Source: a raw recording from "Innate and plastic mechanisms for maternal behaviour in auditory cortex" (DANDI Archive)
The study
The authors imaged calcium in excitatory or inhibitory neurons of the auditory cortex of female mice while playing pure tones, pup distress calls, and calls morphed in tempo. Virgin females were recorded before and during co-housing with a mother and litter, to ask how much of the cortex's sensitivity to pup calls is innate and how experience shapes it.

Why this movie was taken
It is a baseline recording from a pup-naive virgin female (C57BL/6), before co-housing. Tempo-morphed pup calls (changed interval between syllables) were played; the session label lists calls j1a (non-prototype) and 61f (prototype). Sound times are not stored. In vivo two-photon imaging of a calcium indicator (type not recorded) in inhibitory neurons; a cell brightens as calcium rises with firing. One grey panel, about 0.26 s per frame, 0 to 58.11 s, an excerpt (raw frames 557-790 of 980). Centred running mean of 7 frames (1.8 s) and 1.3 px smoothing, so brief events are blurred in time; fine flickering grain is photon noise. Fixed contrast; no motion or bleaching correction, so the whole picture may shift. Scale not recorded; picture may be rotated or mirrored.

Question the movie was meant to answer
Do inhibitory neurons of a pup-naive female change in brightness during the recording, which ones, when, and together or separately?

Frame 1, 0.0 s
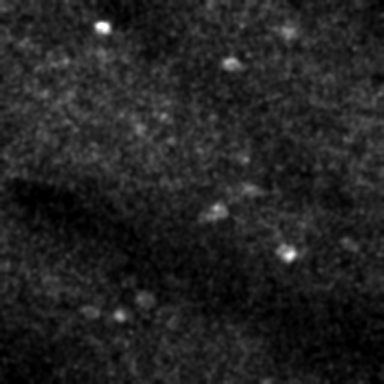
This is a patch of auditory cortex in a pup-naive female, where the calcium indicator reports on inhibitory neurons only. These GABA-releasing cells are a minority in mouse cortex (roughly a fifth of neurons or fewer), which fits the dozen or so scattered somata here. Excitatory neurons presumably fill much of the unlabelled tissue between them. Sound normally drives interneurons through thalamic and local excitatory input; spikes open voltage-gated calcium channels, and the indicator brightens, then fades over a second or so as calcium is cleared. Their GABA output shapes the timing and selectivity of neighbouring excitatory cells, so the recording asks whether pup-call tempo engages this inhibition before maternal experience.

At this moment a few somata stand out: a small, compact, very bright one, another beside a paired group of cells at mid-field, and a loose cluster of dimmer ones across the dark oblique band. That band is probably the shadow of an overlying blood vessel. The diffuse haze is probably labelled dendrites and axons plus out-of-focus light. One frame cannot separate high calcium from heavy indicator expression, so the bright cells may be firing or simply well filled; only changes from each cell's own baseline will tell.

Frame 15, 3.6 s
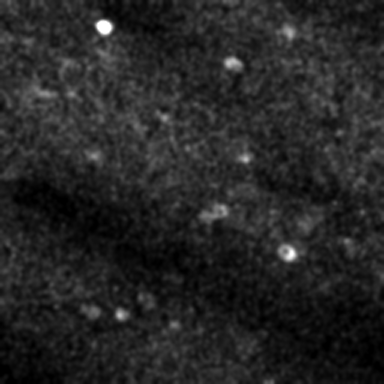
The labelled inhibitory tissue brightens together, modestly and briefly, while also sliding through the focal plane. The haze rises across most of the field to about 1.0 s, dims by 2.8 s and is climbing again at 3.6 s. Because that haze is probably dendrites and axons of many labelled cells, a widespread rise would suit a volley of interneuron firing. Two small spots above the vessel shadow, perhaps neurites, brighten and fade with it. The picture shifts slightly sideways at the same moment, however, so this first rise is not clean evidence of calcium.

Depth motion, probably from breathing or slow brain movement, explains other changes better. The bright soma below and beside the mid-field pair turns from a filled blob into a ring, as does one member of the pair. That fits a section through the nucleus, which GCaMP-type indicators usually leave dark. An elongated profile above the pair fades while a soma-sized patch appears just above the shadow.

The compact brightest cell grows larger and brighter from 0 to 1.5 s and stays so; its core is at the display ceiling, so focus and a calcium rise cannot be separated. The other well-defined somata hold nearly steady.

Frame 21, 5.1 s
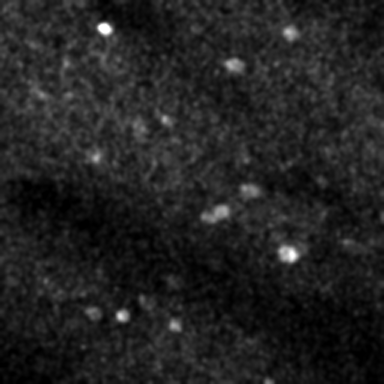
Many inhibitory neurons and the haze around them brighten together, peaking near 4.4-4.6 s and falling by 5.1 s. The haze gains about a fifth over most of the field. The middle of the small somata beyond the vessel shadow brightens by more than half from 3.1 s, the rightmost small soma there nearly doubles, and the soma near the upper edge, the fainter member of the mid-field pair and the patch above the shadow rise too. Shared excitatory input, from a sound or from the animal's own state, could recruit such scattered cells at once, with their neurites supplying the haze.

Movement confuses the picture, because the well-defined cells shift the same way during the rise, which calcium cannot do. Depth change also accounts for the rings filling in again and for the exchange above the pair, where the elongated soma returns while a small profile farther up dims progressively. The compact brightest cell shrinks late, as calcium clearance or lost focus could each produce. A shared rise in calcium is therefore likely but mixed with motion, and it cannot yet be assigned to a pup call.

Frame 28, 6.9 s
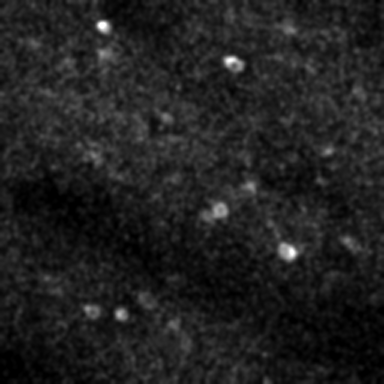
The shared brightening of the inhibitory tissue ends: the haze sinks back, and the soma near the upper edge and the small somata beyond the vessel shadow fade with it, as they would while calcium is cleared after a volley. Only the compact brightest cell had begun to dim earlier, and it continues to shrink.

One neuron does the opposite. The soma in the upper middle brightens from about 6.1 s and keeps climbing to 6.9 s, its cytoplasm becoming a bright, lopsided rim around a dark nucleus. Firing would raise cytoplasmic calcium in just this compartment, but a new section through the nucleus could also expose the rim.

Motion clearly contributes. The well-defined cells drift the same way, one member of the mid-field pair becomes a ring again, the elongated soma above it shrinks, and a patch emerges beneath the compact brightest cell. The large bright soma below the pair stays filled, so this is not simply the 3.6 s plane.

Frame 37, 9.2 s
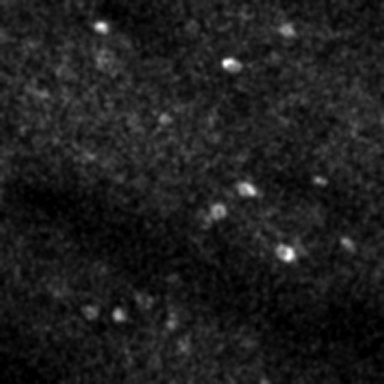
The inhibitory neurons are most simply read as being cut at yet another depth, with the elongated soma just above the mid-field pair as the one possible calcium rise. That cell climbs from a faint patch at about 7.2 s to a bright body by 8.4-8.7 s, then roughly holds, while its ring-shaped neighbour in the pair barely changes. Firing could do this, but the soma also changes outline and briefly shows a tapered end, probably the base of a dendrite, as expected when the plane moves through the cell.

Other cells support motion: the large soma below the pair hollows into a ring, and farther right one small profile fades while another appears below it. The soma near the upper edge returns gradually over the same seconds. The upper-middle soma stays bright but its dark nucleus disappears, so its earlier candidate rise now looks more like a change of section. The cells do not brighten together, and none can be tied to a call.

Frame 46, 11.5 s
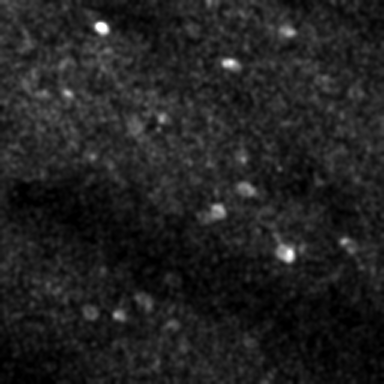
The inhibitory neurons begin to brighten together at the end of this interval, after several quiet seconds. From about 10.5 s the haze above the vessel shadow climbs, and the compact brightest cell and a spot smaller than a soma, below and to one side of it, climb too; all are still rising at 11.5 s. The small central soma above the shadow starts to follow. Picture drift is now slight, so a volley of firing that loads somata and neurites with calcium explains this joint rise better than movement does.

Other changes still look like a change of depth. The large soma below the mid-field pair fills in from a ring, and from about 10.2 s a thin process extends from its upper side, probably a dendrite entering the focal plane; it is far too fast to be growth. The small profile to the right of the pair disappears by 10.8 s. The elongated soma above the pair fades steadily over these two seconds, while its ring-shaped neighbour fills. Calcium clearance could dim the elongated cell, but the exchange of structures around it weakens its case as a firing cell.

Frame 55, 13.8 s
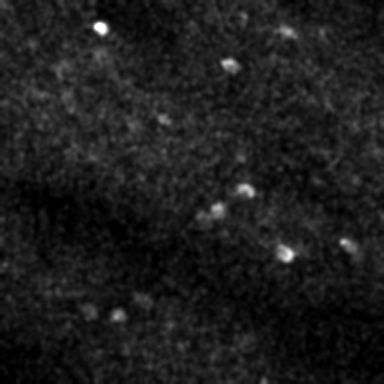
Several inhibitory elements complete a shared transient: the haze above the vessel shadow peaks at about 12.0 s, roughly 30% above its flanks, and is back down by 13.8 s. The small central soma brightens and peaks near 12.3 s, and the compact brightest cell peaks near 12.5 s before its saturated core shrinks. The spot left open at 11.5 s peaks at about 12.3 s, and a second small spot just above it peaks near 12.8 s; both fade with the haze. Rises this closely timed suit a volley of firing carried by neurites and some somata, strongest in the upper part of the field and weak in the cells on the other side of the vessel.

Depth change continues alongside. A small dark gap beside the central soma, perhaps a capillary in cross-section, closes by 13.8 s, which firing would not readily explain, and the large soma below the mid-field pair loses its process. The elongated soma above the pair brightens as a crescent around a dark centre, probably cytoplasm around its nucleus, and holds after the haze has fallen, so it is not simply part of the shared event.

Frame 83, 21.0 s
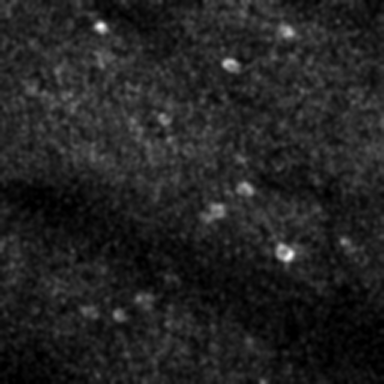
Two inhibitory neurons lose signal over several seconds, one after the other, while the haze around them stays quiet. The elongated soma above the mid-field pair is brightest at about 13.8-15.1 s, fades to a low near 19.7 s and partly recovers by 21.0 s. The tapered soma to the right of the large bright one strengthens by about a third to 15-18 s, then dims to a faint spot. The large soma between them stays bright throughout, so neither bleaching nor a uniform loss of signal explains this.

Waning firing with calcium clearance could produce staggered, cell-specific falls like these. A slow change of depth remains at least as likely: the elongated cell's crescent fills as it dims, the tapered cell loses most of its body, and the large soma opens into a clearer ring.

From about 20 s the haze starts to brighten across the field, and the soma near the upper edge recovers with it. That is the onset of another shared rise, about ten seconds after the start of the last one, while the two cells above had followed their own course.

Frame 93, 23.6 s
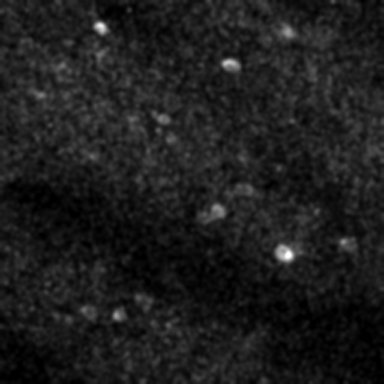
The inhibitory tissue brightens and dims as a whole. The haze peaks at about 21.8 s, roughly 30% up above the vessel shadow and by smaller amounts elsewhere, and has fallen by 23.6 s. The small central soma, a patch beside it, the spot farther toward the edge and the small profile above the elongated soma peak with it, near 22.0-22.5 s. This second clear rise comes about ten seconds after the one at 12 s, while the well-defined cells hardly shift sideways. A volley of firing across many neurites, with a few somata in the plane taking part, explains it better than a depth change; sound is an obvious candidate, though its timing is unknown here.

Not every cell joins. The elongated soma above the mid-field pair loses its partial recovery, fading from about 21.8 s to a broad, faint arc. Calcium clearance would not by itself turn a compact body into a wider outline, so lost focus is likely. The large bright soma fills from a ring by 22.8 s, while the tapered cell to its right regains part of its body. Depth drift and shared activity are therefore acting at the same time.

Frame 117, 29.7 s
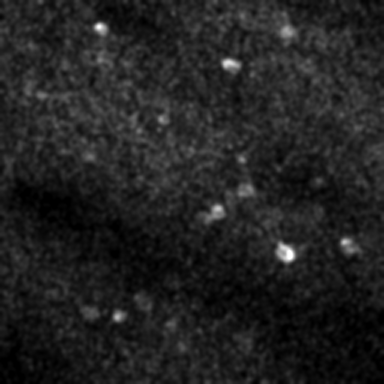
Three neighbouring inhibitory neurons brighten and dim together, largely apart from the haze. From 23.6 s the elongated soma above the mid-field pair and the tapered soma to the right of the large bright one both strengthen, and the large soma itself gains about a quarter. All are high at 26-28 s and weaker by 29.7 s, though the tapered cell remains above its starting level. The haze rises only slightly, near 26.5 s. Shared input to these cells could make them fire for a few seconds, with calcium clearing afterwards.

A slow excursion in depth explains at least part of it. The elongated cell goes from a broad arc to a compact body, then a ring and an irregular patch, while the tapered cell gains its full body before splitting into two lobes. Over the same seconds the compact brightest cell shrinks and then recovers, and by 29.7 s the large soma shows a pointed tip, probably the base of a dendrite. A joint response of these cells is possible but unproven. At the very end the haze begins to brighten again.

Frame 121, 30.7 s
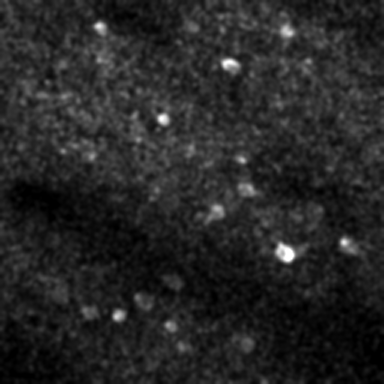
A shared burst is now under way in the inhibitory tissue, the third clear haze rise at intervals of nine to ten seconds. Between 29.7 and 30.7 s the haze brightens over almost the whole field, reaching about 30% above its quiet level. Many somata brighten with it: the small central one above the vessel shadow, the middle and rightmost small ones beyond it, the somata near the upper edge and in the upper middle, the small profile above the elongated soma, and modestly the large bright one. The well-defined cells barely move sideways, and the dark tissue in the lower corner stays dark, which argues against motion or a gain change. Common excitatory input, perhaps sound, would recruit scattered interneurons and their neurites in this way.

The central soma gives the strongest response. It more than doubles, in place and with almost no change in width, as cytoplasm filling with calcium should; the temporal averaging would stretch even an abrupt onset into this ramp. Several broad, dim profiles emerge beyond the shadow as a faint one disappears to the right of the elongated soma, so some change of section is still mixed in.

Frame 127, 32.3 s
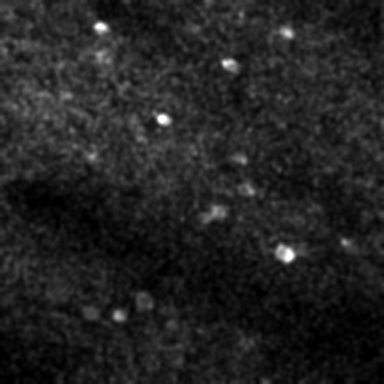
The shared burst ends first in most of the field and lasts longest above the vessel shadow. The haze on the right and beyond the shadow is falling by about 31.7 s, along with the rightmost small soma and the broad profiles there, while the haze around the small central soma stays high. That soma peaks at 31.5-31.7 s, nearly a second after the haze, and is still bright at 32.3 s. Somatic calcium outlasting that in fine neurites would be expected, because a soma has more volume to clear for its surface, so its persistence does not count against shared input. Continued spiking could also sustain it. Its body becomes somewhat oval with a short projection, perhaps the base of a neurite.

The compact brightest cell and the patch beneath it now brighten, a second or two after the others.

Depth change still explains some cells. The tapered soma loses its body from about 31.7 s, leaving a small spot as it did around 21 s, and the ring-shaped member of the mid-field pair spreads into two lobes. Two small somata beyond the shadow largely hold.

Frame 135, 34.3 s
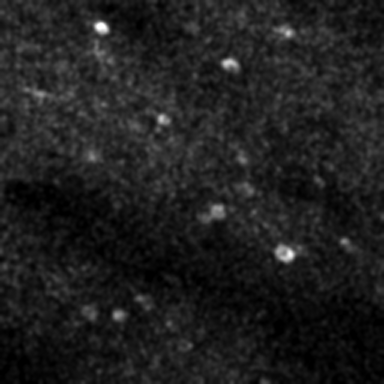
The haze above the vessel shadow stays bright to about 33.3 s and then subsides, and inhibitory neurons there follow staggered courses. The small central soma is still bright at 32.5 s and dims in place to under half its peak gain by 34.3 s, completing a rise and fall of about four seconds without a sideways shift. Calcium clearance after a bout of spiking fits this well, since it began with a field-wide rise. The compact brightest cell instead rises to a maximum near 33.5 s, with its core back at the display ceiling, before easing. Either a later bout of input or different firing durations could stagger the two.

At the same time the cells are clearly being cut differently, so depth motion is also strong here. The upper-middle soma becomes a crescent around a dark nucleus, and the large soma opens into a ring. The central cell's projection shrinks, and the tiny spot beneath it reappears. Thin processes, probably dendrites or axons, sharpen from about 33.3 s below the compact brightest cell and in the haze nearby. The large soma and two small ones beyond the shadow largely hold their signal.

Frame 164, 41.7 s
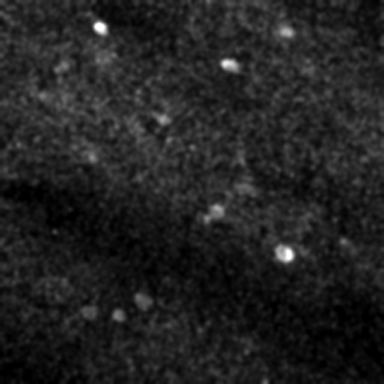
Two groups of inhibitory neurons take turns over these seven seconds, each apparently for its own reason. The small central soma above the vessel shadow keeps dimming until it is almost lost at 37.9 s, together with a patch nearer the shadow and the surrounding haze, as expected while calcium settles after the last burst. The elongated soma above the mid-field pair and the tapered cell strengthen instead, strongest around 36.9-37.9 s while the haze is quiet. Their outlines change as they do so, and a thin process in the haze is lost, which suits a slow change of depth.

The tapered cell is already fading by 38.4 s and shrinks to a faint spot by 41.7 s. From about 39-40 s the haze, the central soma and the patch begin to brighten, and the compact brightest cell climbs more steeply after 41 s, so another shared rise is starting, about ten seconds after the one near 31 s. Interneurons that inhibit one another could alternate like this, but the delay between one group fading and the other rising does not require it.

The large soma stays bright throughout, and the upper-middle crescent fills in.

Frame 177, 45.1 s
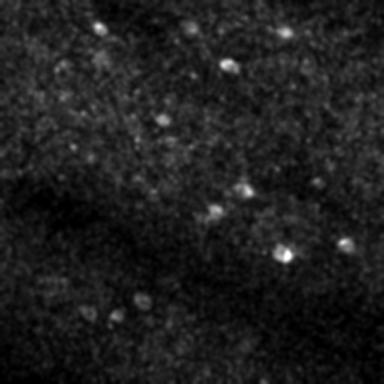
Another shared burst sweeps the inhibitory tissue above the vessel shadow. The haze peaks at about 42.9 s, some 40% above its flanks, and the compact brightest cell and two small spots near it peak at 42.5-43.5 s. The small central soma peaks at 43.5-44.0 s, trailing the haze as it did in the burst near 31 s. All have largely fallen by 45.1 s. Repetition of the same members, with the soma again lagging, strengthens the case for calcium and for a common input.

The elongated soma above the mid-field pair and the tapered soma beside the large bright one strengthen later, from about 42.8-43.5 s, and are still high at 45.1 s when the haze has gone. This is their third joint rise, after those near 26 and 37 s. Because the other two came while the haze was nearly quiet, a swing that brings two cells at similar depth back together is the simpler reading, though slower shared firing is possible.

Such a swing is visible elsewhere: the dark gap beside the central soma, perhaps a capillary, closes by 43.5 s as a beaded process, probably a neurite, appears nearby and then breaks up, and the dim somata beyond the shadow turn hollow.

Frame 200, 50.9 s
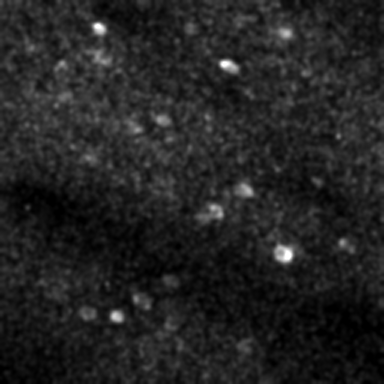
The elongated soma above the mid-field pair and the tapered soma beside the large bright one stop moving together, which weakens the idea of a shared drive behind their repeated joint rises. Both weaken to about 47.1 s, but the elongated cell then recovers by 48.9-49.9 s while the tapered cell shrinks to two small lobes. The large soma and the upper-middle soma also brighten near 49 s. The small central soma stays dim around 47-49 s, when the dark gap beside it, perhaps a capillary, reopens, so depth change still accounts for part of this.

From about 50 s another shared rise begins in the inhibitory tissue. The haze climbs above and beyond the vessel shadow, and the middle of three small somata beyond the shadow strengthens to a compact, bright body at 50.9 s, while its two neighbours change much less. That cell had also brightened with the haze near 4.6 and 31 s, so calcium entry during common input is a good reading of its rise. A patch beside the central soma, another beneath the compact brightest cell and two small spots near it brighten over the same second.

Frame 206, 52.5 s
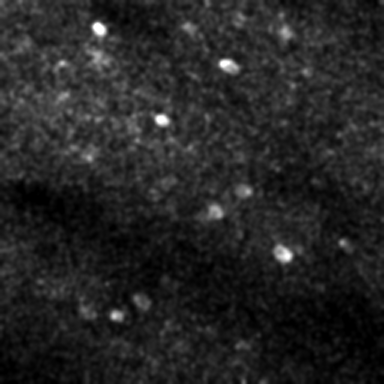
The inhibitory tissue reaches its strongest shared burst of the excerpt. The haze above the vessel shadow peaks at about 52.2 s, half again above its flanks, with a rise of about a fifth on the right and beyond the shadow. The small central soma climbs from about 51.2 s and nearly doubles by 52.5 s, in place and no broader, its core near the display ceiling. The compact brightest cell, the patch beneath it, two small spots and a faint soma near the upper edge rise too. The dark tissue in the lower corner does not change, so this is not a gain change. A volley of common input that loads somata and neurites with calcium explains it well. This is the third time the central cell has peaked within a second after the haze.

The burst does not recruit every cell: the elongated, tapered and large somata dim or hold, so inhibitory neurons in one small patch differ in what drives them. Some change of section continues, since the patch beside the central cell becomes diffuse and the large soma fills from a ring into an oval. The middle soma beyond the shadow stops rising and weakens slightly.

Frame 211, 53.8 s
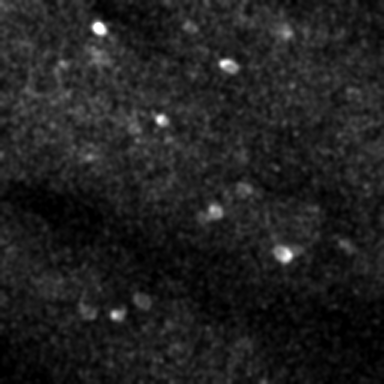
The shared burst subsides, fastest in the neurites and more slowly in the somata. The haze above the vessel shadow loses well over half of its gain by 53.8 s, and the small spots fade with it. The small central soma holds near the display ceiling to about 53.0 s, then dims in place but is still bright, as it would if spiking eased and calcium began to clear. Faster clearance from thin processes than from a cell body is the usual order. The compact brightest cell stays high.

The central soma also becomes smaller and lopsided, and the patch beside it shows clearly again, so a small change of section accompanies its fall. Other cells support some movement in depth. The elongated soma above the mid-field pair thins to a faint outline, and the tapered cell loses its bright spot, leaving a dim streak. A dim side profile sharpens beside the large soma, and fine processes, probably dendrites or axons, emerge in the haze and from the leftmost small soma beyond the shadow. These changes do not account for the common fall of haze and spots.

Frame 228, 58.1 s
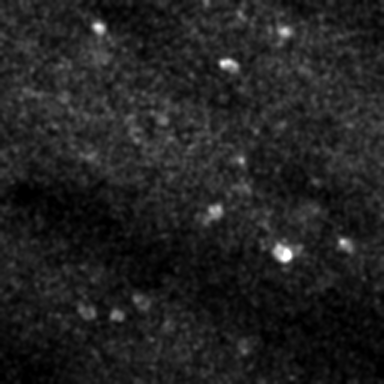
The small central inhibitory neuron completes its fall: its soma dims in place to a weak patch by 55.3 s and nearly merges with the haze by 56.6 s. Its rise and decay of a few seconds, peaking just after the haze, has the shape of a calcium transient. The dark gap beside it, perhaps a capillary, reopens as it fades, so a shift in depth may deepen the loss. The compact brightest cell stays high to about 55 s before it shrinks and dims.

The remaining changes look more like depth. The elongated soma above the mid-field pair nearly vanishes while the small profile above it emerges by 57.3 s, repeating an earlier exchange. The tapered cell returns from a faint streak to a compact body, this time without the elongated cell.

Over the whole excerpt, the haze and a subset of these neurons brighten together repeatedly, most clearly near 12, 22, 31, 43 and 52 s, while other cells come and go separately as the tissue drifts. Central and compact cells and the middle soma beyond the vessel shadow are the best somatic participants. The near ten-second rhythm suggests sound presentations, but without sound times this movie alone cannot confirm it.

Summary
Inhibitory neurons are the only labelled cells here. When they spike, calcium enters and the indicator brightens; their GABA then shapes the timing and selectivity of neighbouring cells. A dozen or so somata lie in a haze that is probably neurites plus out-of-focus light. In another labelled interneuron population such a haze reported collective spiking (PMC6338468).

Two processes overlap. First, the haze and a subset of somata brighten together, most clearly near 12, 22, 31, 43 and 52 s, by 30-50% above the vessel shadow. The burst near 31 s reaches almost the whole field. Similar rises at 1 and 4.4 s are mixed with sideways motion. The small central soma nearly doubles or more at 31, 43 and 52 s, without growing broader, and peaks up to a second after the haze. Second, tissue drifts through the focal plane: somata turn into rings and refill, and a process joins one at 10-11.5 s. The elongated and tapered somata brighten jointly near 26, 37 and 44-45 s, mostly out of step with the haze.

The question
Largely answered. Inhibitory neurons of this pup-naive female do change in brightness, together and separately. Together: the haze, the central soma, the compact brightest cell (12, 33, 43, 52-55 s), the middle soma beyond the vessel shadow (4.6, 31, 51 s), and small spots and patches. Separately: the elongated and tapered somata, where changing outlines favour depth movement.

Depth motion is a weak explanation for the shared rises. They come without matching sideways shifts or shape changes, and dark tissue does not brighten. Two other recordings of this mouse show even larger haze rises about 10 s apart. Across four recordings from two naive mice, the rises keep a common place in a 40-frame (about 10 s) cycle counted from the start of recording. A fixed sound schedule would do this, so they are probably sound-evoked, directly or through arousal or movement. Sound times are missing, so neither the trigger nor any preference for tempo can be shown.

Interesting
1. Shared rises vary in size and members: 12 s is confined mainly to the upper field, 31 s is nearly everywhere, and 52 s is strongest above the vessel shadow. Different call tempos or the animal's state could cause this. Confidence is moderate that it is real, low about its cause. Aligning the full recording to the sound log and to movement and pupil would test it.

2. The elongated and tapered somata return together several seconds to about ten seconds apart, then separate after 47 s. Slow vessel dilation or body movement could be displacing the cortex. Movement is fairly likely, its cause a guess. Axial shifts of several microns do occur in awake imaging (PMC7318612). A calcium-independent red label would separate motion from calcium.

3. The compact brightest cell never shows a dark nucleus, while several others become rings. It may be cut off-centre or saturated, or its indicator may have entered the nucleus, which accompanies overexpression and disturbed calcium signals (PMC5904127). Yet it still brightens with the haze. Confidence is low. A z-stack at lower gain, then nuclear and interneuron-subtype staining, would tell.

